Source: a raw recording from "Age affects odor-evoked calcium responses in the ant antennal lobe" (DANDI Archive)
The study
The authors image odour-evoked calcium signals in the antennal lobe of living clonal raider ants (Ooceraea biroi) and ask whether odour coding differs between young, nurse-like workers (about two weeks old) and older, forager-like workers (about two months old). Ants received five general odorants, two alarm pheromones or paraffin oil solvent; odorants were used at 3% or 48%.

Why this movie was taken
It is one of many recordings in that collection, not chosen for what it shows. A 61-day-old worker received 3% propionic acid, a general odorant, triggered from 2.4 to 7.4 s. GCaMP6s reports calcium in Orco-positive olfactory sensory axons in the glomeruli. Right antennal lobe; up is lateral, right is anterior, though the picture may be rotated or mirrored. Top row: mean of 4 planes 25-70 µm deep; bottom row: mean of 4 planes 85-130 µm deep. Left: fluorescence; right: dF/F against the first 3 volumes (dark grey none, brighter a rise, black a fall). 40 volumes, 1.21 s apart, 0 to 47.18 s; 0.385 µm per pixel. Only 8 of 33 planes are used, so other glomeruli are missed. Planes were aligned in x and y only; depth shifts can cause flicker or mottling, and bleaching slow dimming.

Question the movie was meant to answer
Does calcium in the sampled glomeruli change around the odour, and if so where, when and for how long?

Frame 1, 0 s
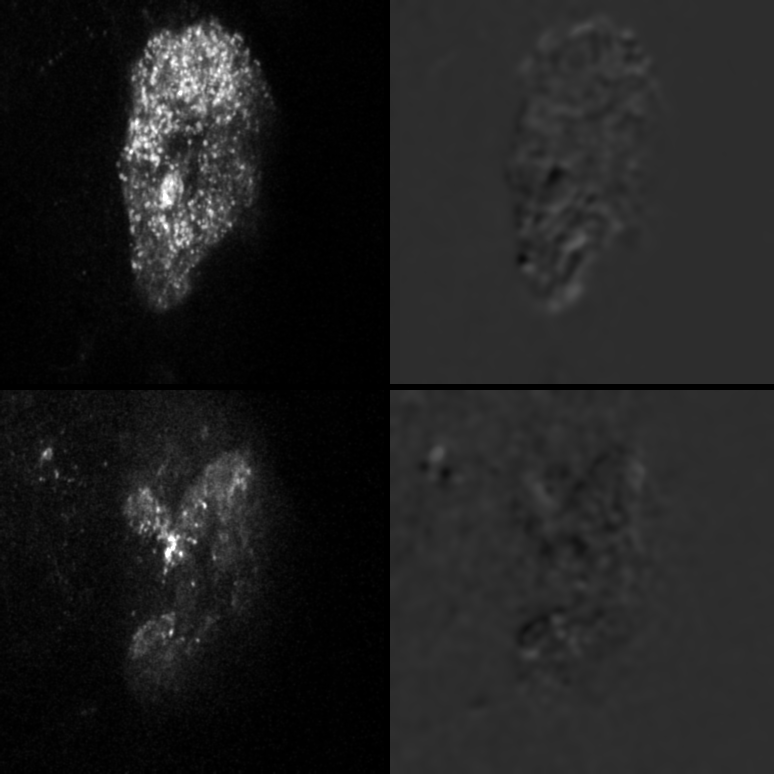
The antennal lobe is the ant's first olfactory relay. Sensory neurons in the antenna send axons here, and in insects generally those sharing a receptor converge on the same glomerulus, where they excite projection neurons and local interneurons. Here GCaMP6s sits only in Orco-positive sensory axons, so a rise would report odour-driven calcium entry into the input terminals, not the output of the lobe. The test is whether 3% propionic acid, starting at 2.4 s, recruits particular glomeruli in this forager-aged worker. In other insects, acids are often detected by ionotropic receptors that do not need Orco, so a weak or sparse response would not mean the ant fails to smell it.

The axons are at rest before the odour. Superficially they fill a dense, punctate neuropil of tightly packed glomeruli; deeper, they form separate lobes around a bright junction, probably where axon bundles branch or converge. This resting brightness reflects sensor expression and axon density as well as calcium. No glomerulus stands out in dF/F, partly because this volume belongs to the baseline. The small paired light and dark patches, including those at the isolated deep bright spot, fit slight tissue movement better than firing.

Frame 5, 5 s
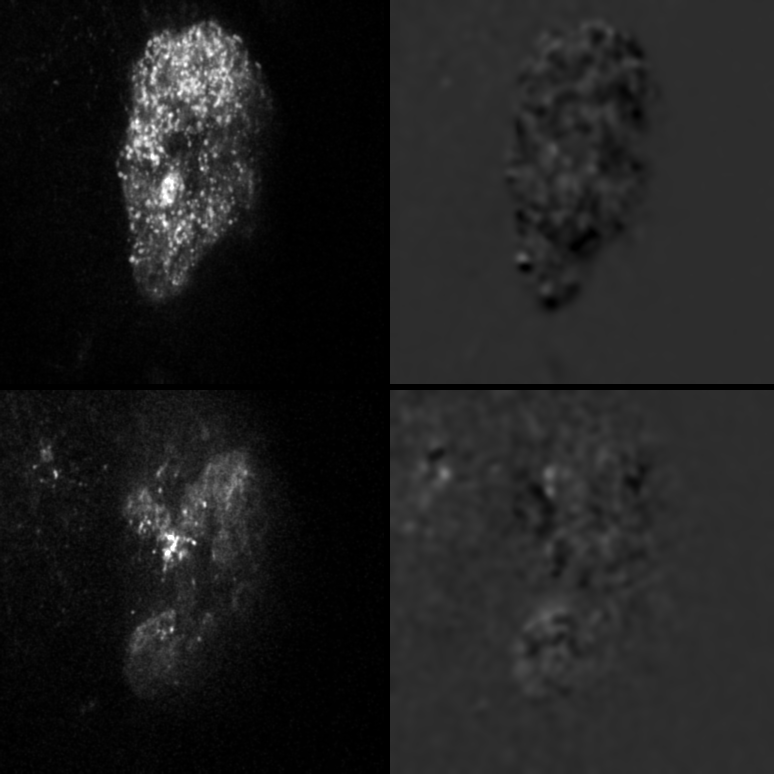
About 2.5 s after the odour trigger, the sampled Orco-positive terminals show no convincing calcium response to propionic acid. Odour-driven firing should open presynaptic calcium channels and brighten a whole glomerulus over successive volumes, but no compartment does this.

The best candidate is the deep lobe set apart from the bright axon junction, which is slightly raised now. It was raised just as much at about 1 s, before the odour, and fell below baseline in the two volumes between. The neighbouring superficial neuropil tends to change the opposite way, as expected if the lobe is shifting in depth, perhaps as the living ant moves.

The superficial neuropil now shows patchy falls. GABAergic interneurons can suppress sensory terminals in other insects, but this fine mottling with paired light and dark spots does not follow glomeruli, so movement is likelier. A weak or delayed response remains possible, since the odour pulse continues until 7.4 s.

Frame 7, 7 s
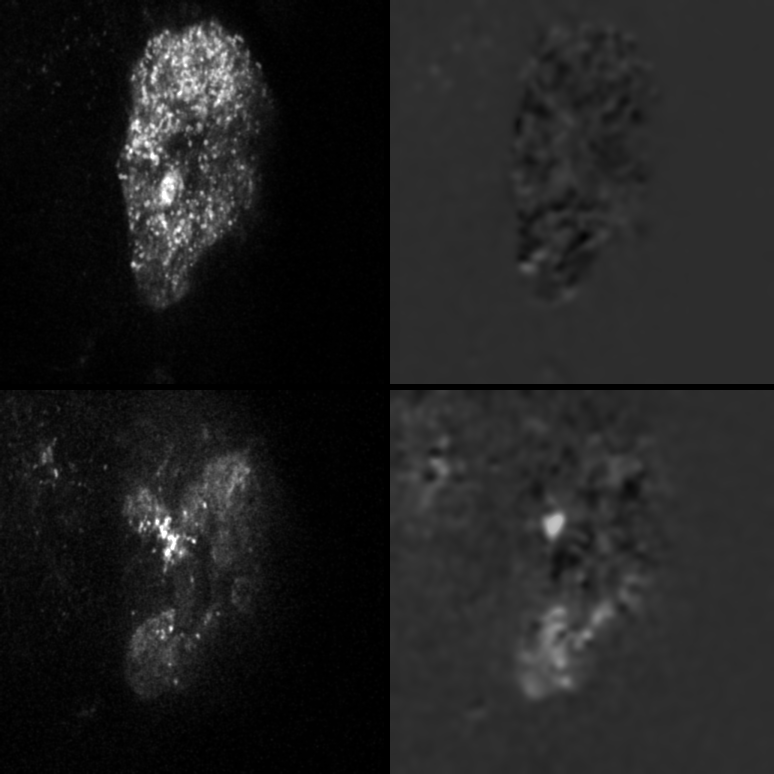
A small group of Orco-positive axons or terminals beside the deep axon junction now gives the first credible calcium response to propionic acid. It brightens about 3.6 s after the trigger, by roughly 60% at 6 s and 90% at 7 s, while the odour is still on. Firing in one small glomerulus, or in axons feeding it, would raise presynaptic calcium in this local, building way. The delay could include odour delivery and GCaMP6s rise time.

Movement is a weaker explanation. The bright points in this patch were already there faintly before the odour, and they brighten in place instead of arriving from the side. The junction axons next to it keep nearly their former brightness, so the patch does not gain at their expense. At 6 s the other deep structures also match their pre-odour appearance as closely as the pre-odour volumes match one another.

The isolated deep lobe swings from a clear fall to a rise while the patch climbs in both volumes. That reversal, together with a strip of neighbouring neuropil, still looks like tissue motion. The superficial terminals show only mottled falls. Whether the patch persists and then decays after the odour ends will be the test.

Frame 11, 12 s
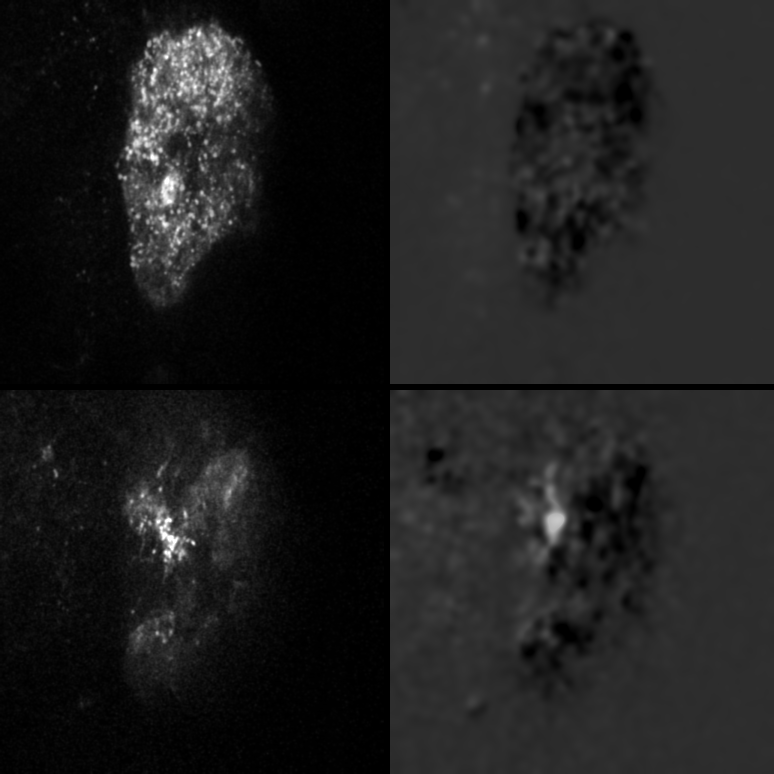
The response beside the deep axon junction outlasts the odour: this small patch of Orco-positive axons or terminals stays at about twice its resting brightness in every volume through 12 s, nearly 5 s after the pulse should end. Lingering odour, continued firing and slow GCaMP6s decay could all prolong a calcium signal. In flies, some Orco-positive sensory axons respond in this prolonged way, starting with the odour and outlasting it (PMC5960692).

The surrounding tissue helps test the movement explanation. A small ring-shaped glomerulus and the strip leading to it appear from 8 to 11 s and vanish at 12 s, when the isolated deep lobe and much of the nearby deep neuropil also drop below baseline. The patch keeps its place, core shape and brightness through this reversal, and its individual points stay where they were. That favours local calcium over displaced axons.

The thin process now visible above the patch is probably an axon moving into focus, since it appears as the other deep structures drop. The superficial terminals still show only patchy falls, with no glomerulus-shaped rise.

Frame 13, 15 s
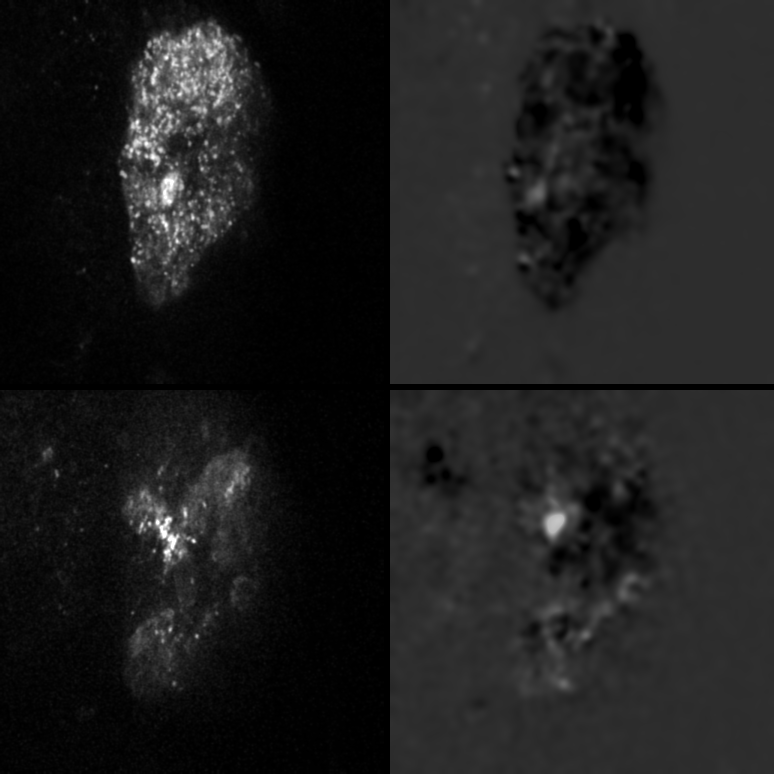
The response patch beside the deep axon junction still shows no clear decay at 15 s, about 7 s after the pulse should end. GCaMP6s usually decays within a few seconds once firing stops, so calcium would need lingering odour or continued firing to stay this high. That makes the response unusually long, although the same points remain bright in the same places, as expected of calcium.

Meanwhile, the lobe is clearly shifting. At 13 s the isolated deep lobe gains a raised rim around a fallen interior, and by 15 s its rise moves to the far end. Beside it, the small ring-shaped glomerulus returns after its absence at 12 s. A raised outline alone does not exclude calcium, because in honeybees many sensory axons branch mainly in the outer region of a glomerulus (PMC4148592), but reappearance together with the lobe's changes fits tissue moving back into the sampled depth. The process above the patch fades again, and the distant deep bright spot remains below baseline. The patch does not follow these swings, so a shared shift does not readily explain it.

Superficial falls broaden. One small rise beside the bright spot there becomes visible, too late and isolated to count as a typical odour response.

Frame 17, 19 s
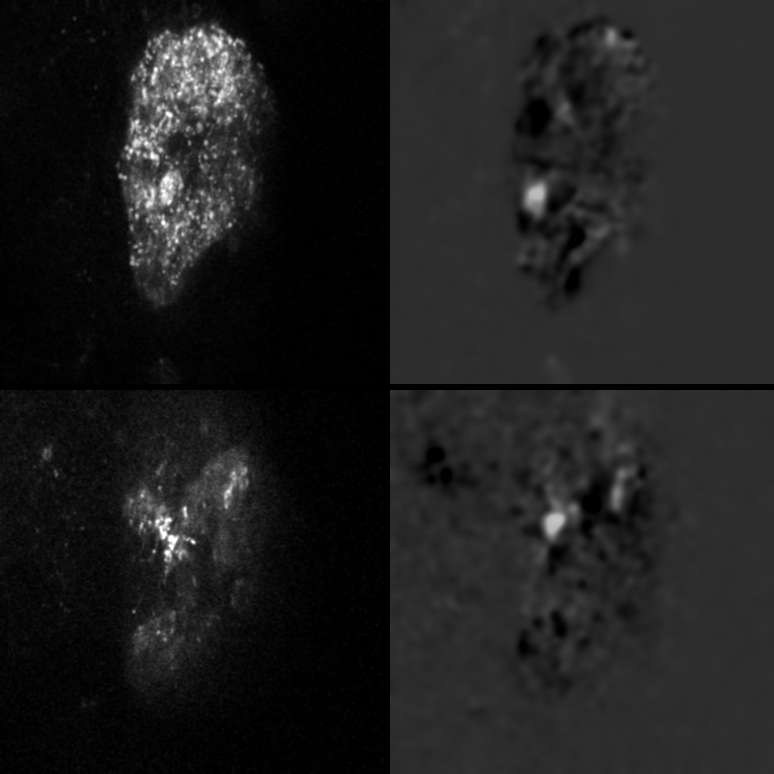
The antennal lobe is most likely shifting again, exposing different Orco-positive axons and terminals in the sampled tissue. The superficial falls ease, and the far edge goes from clearly below baseline to slightly raised, a recovery that bleaching cannot explain. Deeper, the isolated lobe loses its raised rim and the small ring-shaped glomerulus fades, while a narrow strip of the opposite lobe brightens beside a dark patch.

The small superficial rise now grows steadily into a compact spot, from roughly 25% above rest at 15 s to about 70%. Previously dim terminals in one compartment fill in, while the bright glomerulus beside them keeps its internal pattern and loses only about a tenth of its brightness. Slow calcium in one glomerulus therefore fits at least as well as displacement. It builds about 10 s after the odour should end, so it could be late or spontaneous firing.

The patch beside the deep axon junction still shows no decay, almost 12 s after the pulse. Its persistence through changing surroundings favours a lasting calcium signal over a fixed displacement, although a typical odour response would be briefer.

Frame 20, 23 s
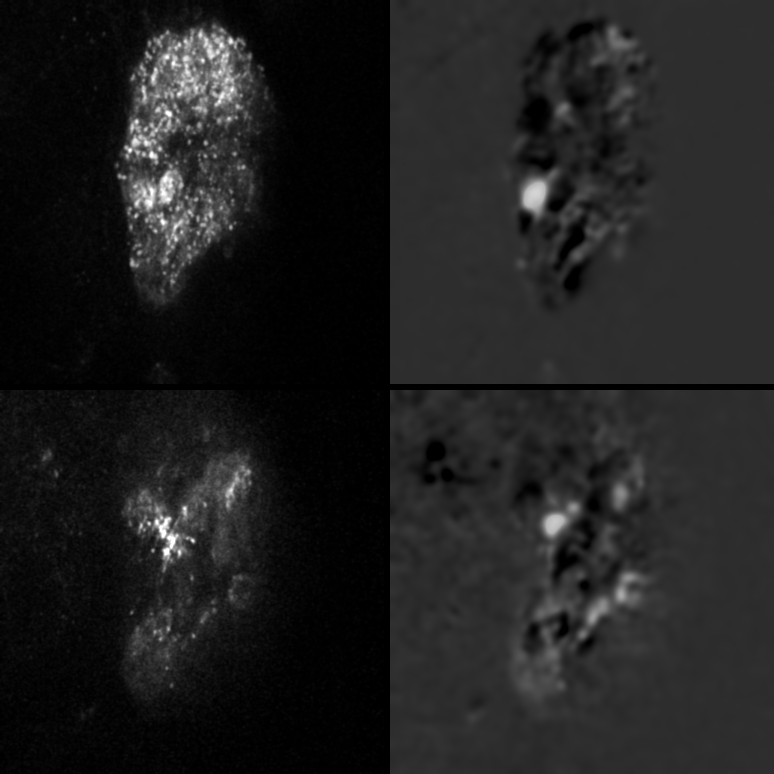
The antennal lobe is probably rocking in depth, while one superficial glomerulus or axon cluster undergoes what looks like a slower calcium rise. Deeper, the ring-shaped glomerulus and the strip leading from it appear at 21 s, fade at 22 s and return at 23 s. The process above the axon junction shows the opposite pattern, strongest at 22 s. Such exchange between structures within single volumes fits tissue passing in and out of the sampled depth better than firing, and the isolated lobe's far end rises again at 23 s.

The superficial spot instead climbs at 21 and 22 s, then levels off at 23 s at more than twice its resting brightness, as a compact structure beside the bright one fills in. Rapid rocking does not explain this. A slow drift should also alter its neighbour, which keeps its pattern while dimming only slightly. If it is calcium, its growth about 14 to 16 s after odour offset suggests late or spontaneous activity rather than a typical propionic acid response.

The narrow strip in the larger deep lobe has also brightened slowly, to about 40% above rest, beside a lasting dark patch. It could be late calcium or drift. The patch beside the junction still shows no clear decay.

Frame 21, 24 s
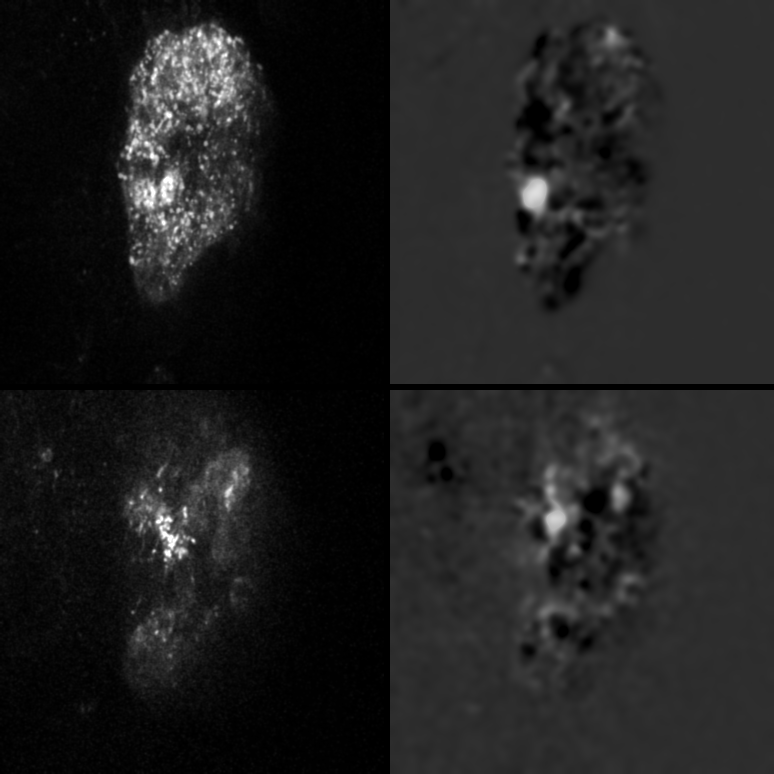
The antennal lobe appears to rock back in depth, reversing within one volume the pattern seen at 23 s. The process above the deep axon junction returns as the strip leading to the ring-shaped glomerulus fades, the ring weakens and the isolated lobe loses its far-end rise. Firing would have to start and stop in several structures at once to do this. Superficially, the outline of another rounded glomerulus sharpens next to the bright pair, without a matching whole-glomerulus rise in dF/F.

The patch beside the junction stays bright but becomes elongated, now continuous with the process. The returning process probably adds to its outline, whereas the patch itself had stayed bright when the process was faint. Its lasting signal therefore does not depend on the process being in the sampled depth.

The superficial spot brightens a little further. The fall beside it also eases in this volume, but the whole lobe is moving, so that easing says little about whether the spot is calcium or drift. Either way, it remains too late for a typical propionic acid response.

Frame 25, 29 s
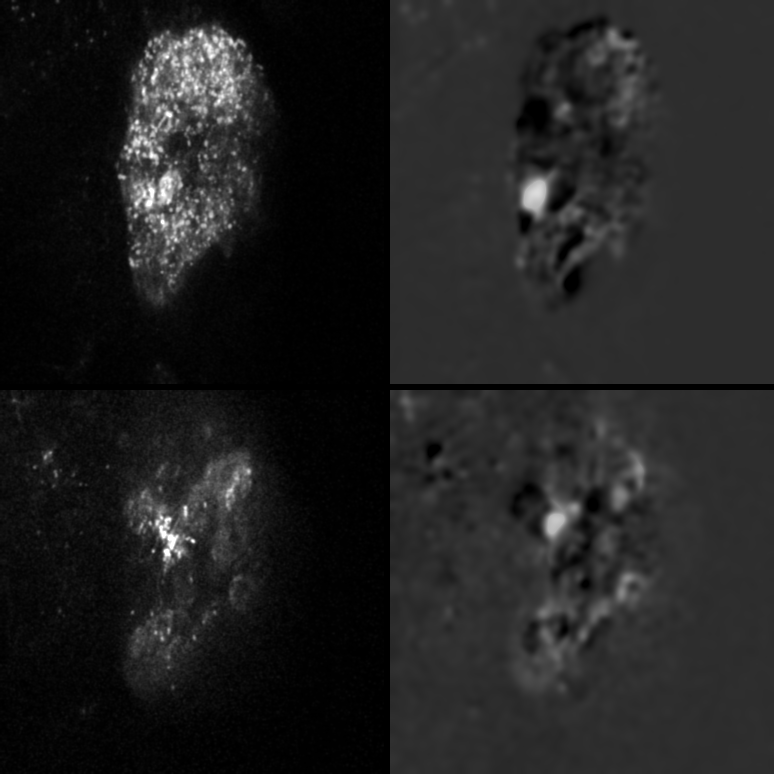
The antennal lobe keeps rocking, mostly between two main positions, with no additional odour-like calcium response. At 25 and 27 s the ring-shaped glomerulus, its strip and the isolated lobe's rim rise together. At 28 s the ring and strip vanish while the process above the deep axon junction returns more strongly, and by 29 s this reverses. Breathing, gut or muscle movements could drive such motion, but this movie cannot identify the source.

The patch beside the junction is caught up in the largest swing. At 28 s it weakens from about 90 to 60% above rest and merges with the process into an elongated band. One volume later it is compact and about twice its resting brightness again. Calcium would not fall and recover exactly as the tissue leaves and returns, so motion explains the dip. The patch's return to the same place and strength fits a lasting calcium signal that briefly moved out of view.

The superficial spot stays strong through these swings, so fast rocking alone does not explain it. The fall beside it eases at 28 s and deepens again by 29 s, following the motion. Slow drift remains possible, but late calcium fits the steady spot better.

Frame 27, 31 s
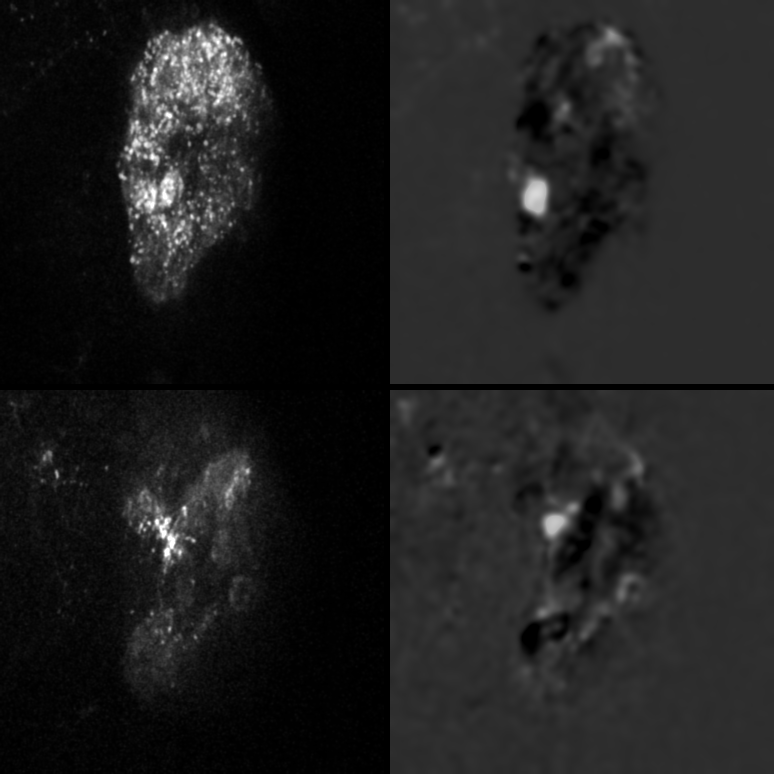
The antennal lobe moves into a third configuration, so my 29 s picture of rocking between two main positions was too simple. At 30 s the isolated deep lobe's far end and the strip leading to the ring-shaped glomerulus rise together. By 31 s the lobe loses that rise, its end nearer the axon junction falls well below baseline and the strip weakens, yet the ring persists and the process above the junction does not return. Falls also broaden across the superficial neuropil and the larger deep lobe. That is too abrupt for bleaching, and its uneven pattern fits tilt or a depth shift better than inhibition of the terminals.

The superficial spot stays strong, while the fall beside it disappears at 30 s and remains absent at 31 s. The spot therefore does not depend on that neighbour dimming, which leaves slow, late calcium plausible, although drift could still sustain it.

The patch beside the junction stays compact, without clear decay about 23 s after odour offset. No new glomerulus responds.

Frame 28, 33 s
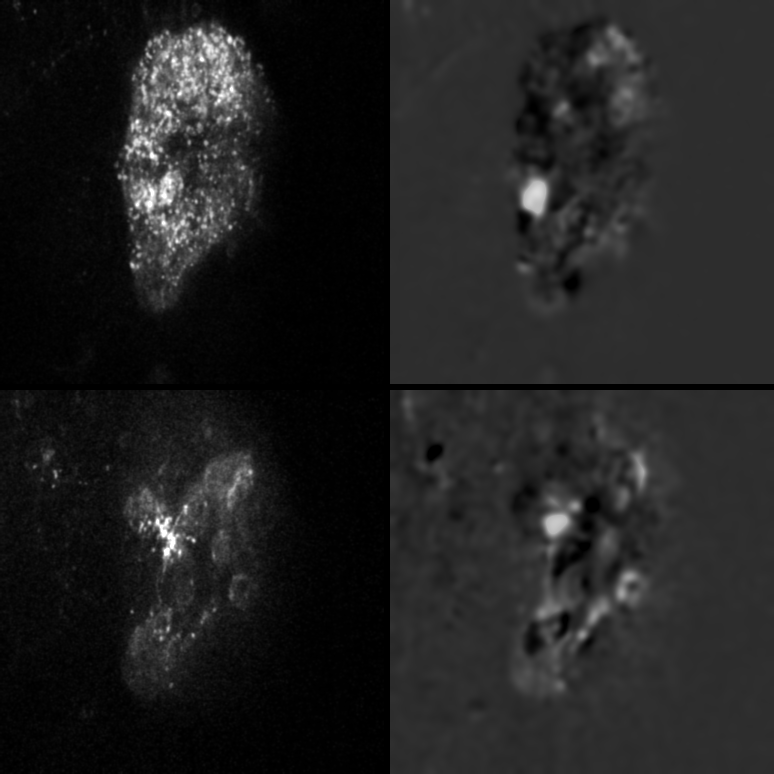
The antennal lobe swings back out of its 31 s position within one volume, which suggests a brief excursion rather than a lasting third configuration. The falls over the superficial terminals ease, and the narrow end of the neuropil goes from below baseline to slightly raised. Such a quick, broad recovery again argues against bleaching, and shifting depth or tilt explains it more simply than the lifting of inhibition.

Deeper, the isolated lobe's far end rises again as the ring-shaped glomerulus and its strip strengthen. Rises also follow part of the larger lobe's edge, and another rounded glomerulus becomes clearer below the axon junction. So many structures changing together fits glomeruli entering the sampled depth better than their terminals starting to fire at once. Faint rises also appear just above the junction patch, so the process there may not strictly alternate with the ring.

The superficial spot and junction patch remain strong and compact through this reversal, about 25 s after odour offset. The patch's indifference to it strengthens the case for sustained calcium. The superficial spot could still be slow calcium or drift.

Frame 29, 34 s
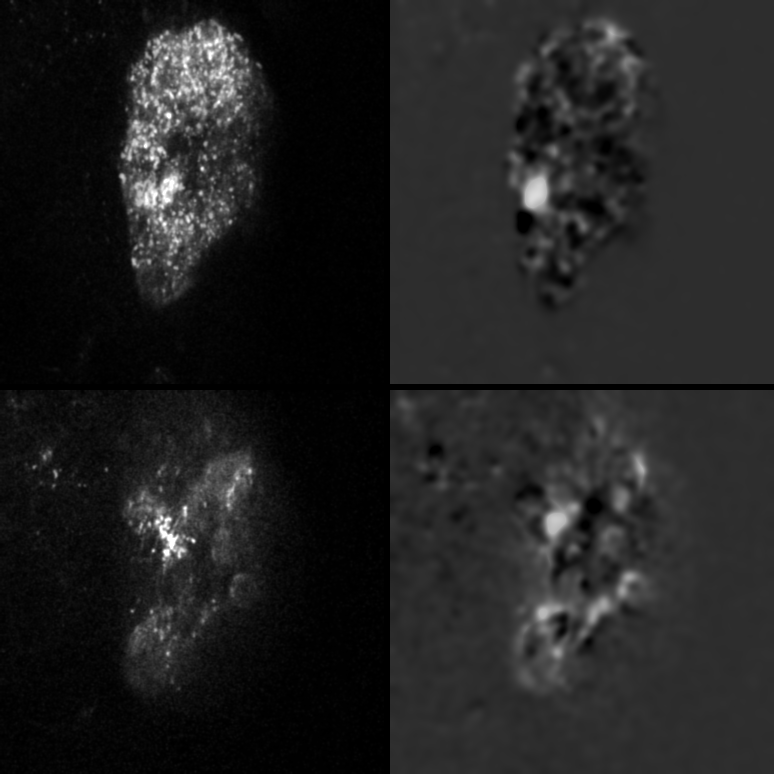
The antennal lobe shifts again within one volume. The middle of the superficial neuropil slides about 0.3 µm toward the narrow end, while the narrow end moves more sideways, and the broad rises break up into fine light and dark mottling. The narrow end loses its faint rise. Odour-driven firing or inhibition should follow whole glomeruli, so this grain fits punctate axon terminals moving relative to their baseline positions.

The superficial spot moves slightly with the neuropil while the fall beside it deepens. That pairing shows how motion shapes the spot's edges, but its strength barely changes. A shift this small cannot explain a signal more than twice the resting level, and slow calcium remains a good candidate.

Deeper, the isolated lobe regains a raised rim as the falls near its junction end shrink. The ring-shaped glomerulus reduces to an arc continuous with its strip, and the rounded glomerulus below the axon junction blurs, again as if depth or tilt changed. The junction patch persists, slightly drawn out on one side, and no additional glomerulus responds about 27 s after odour offset.

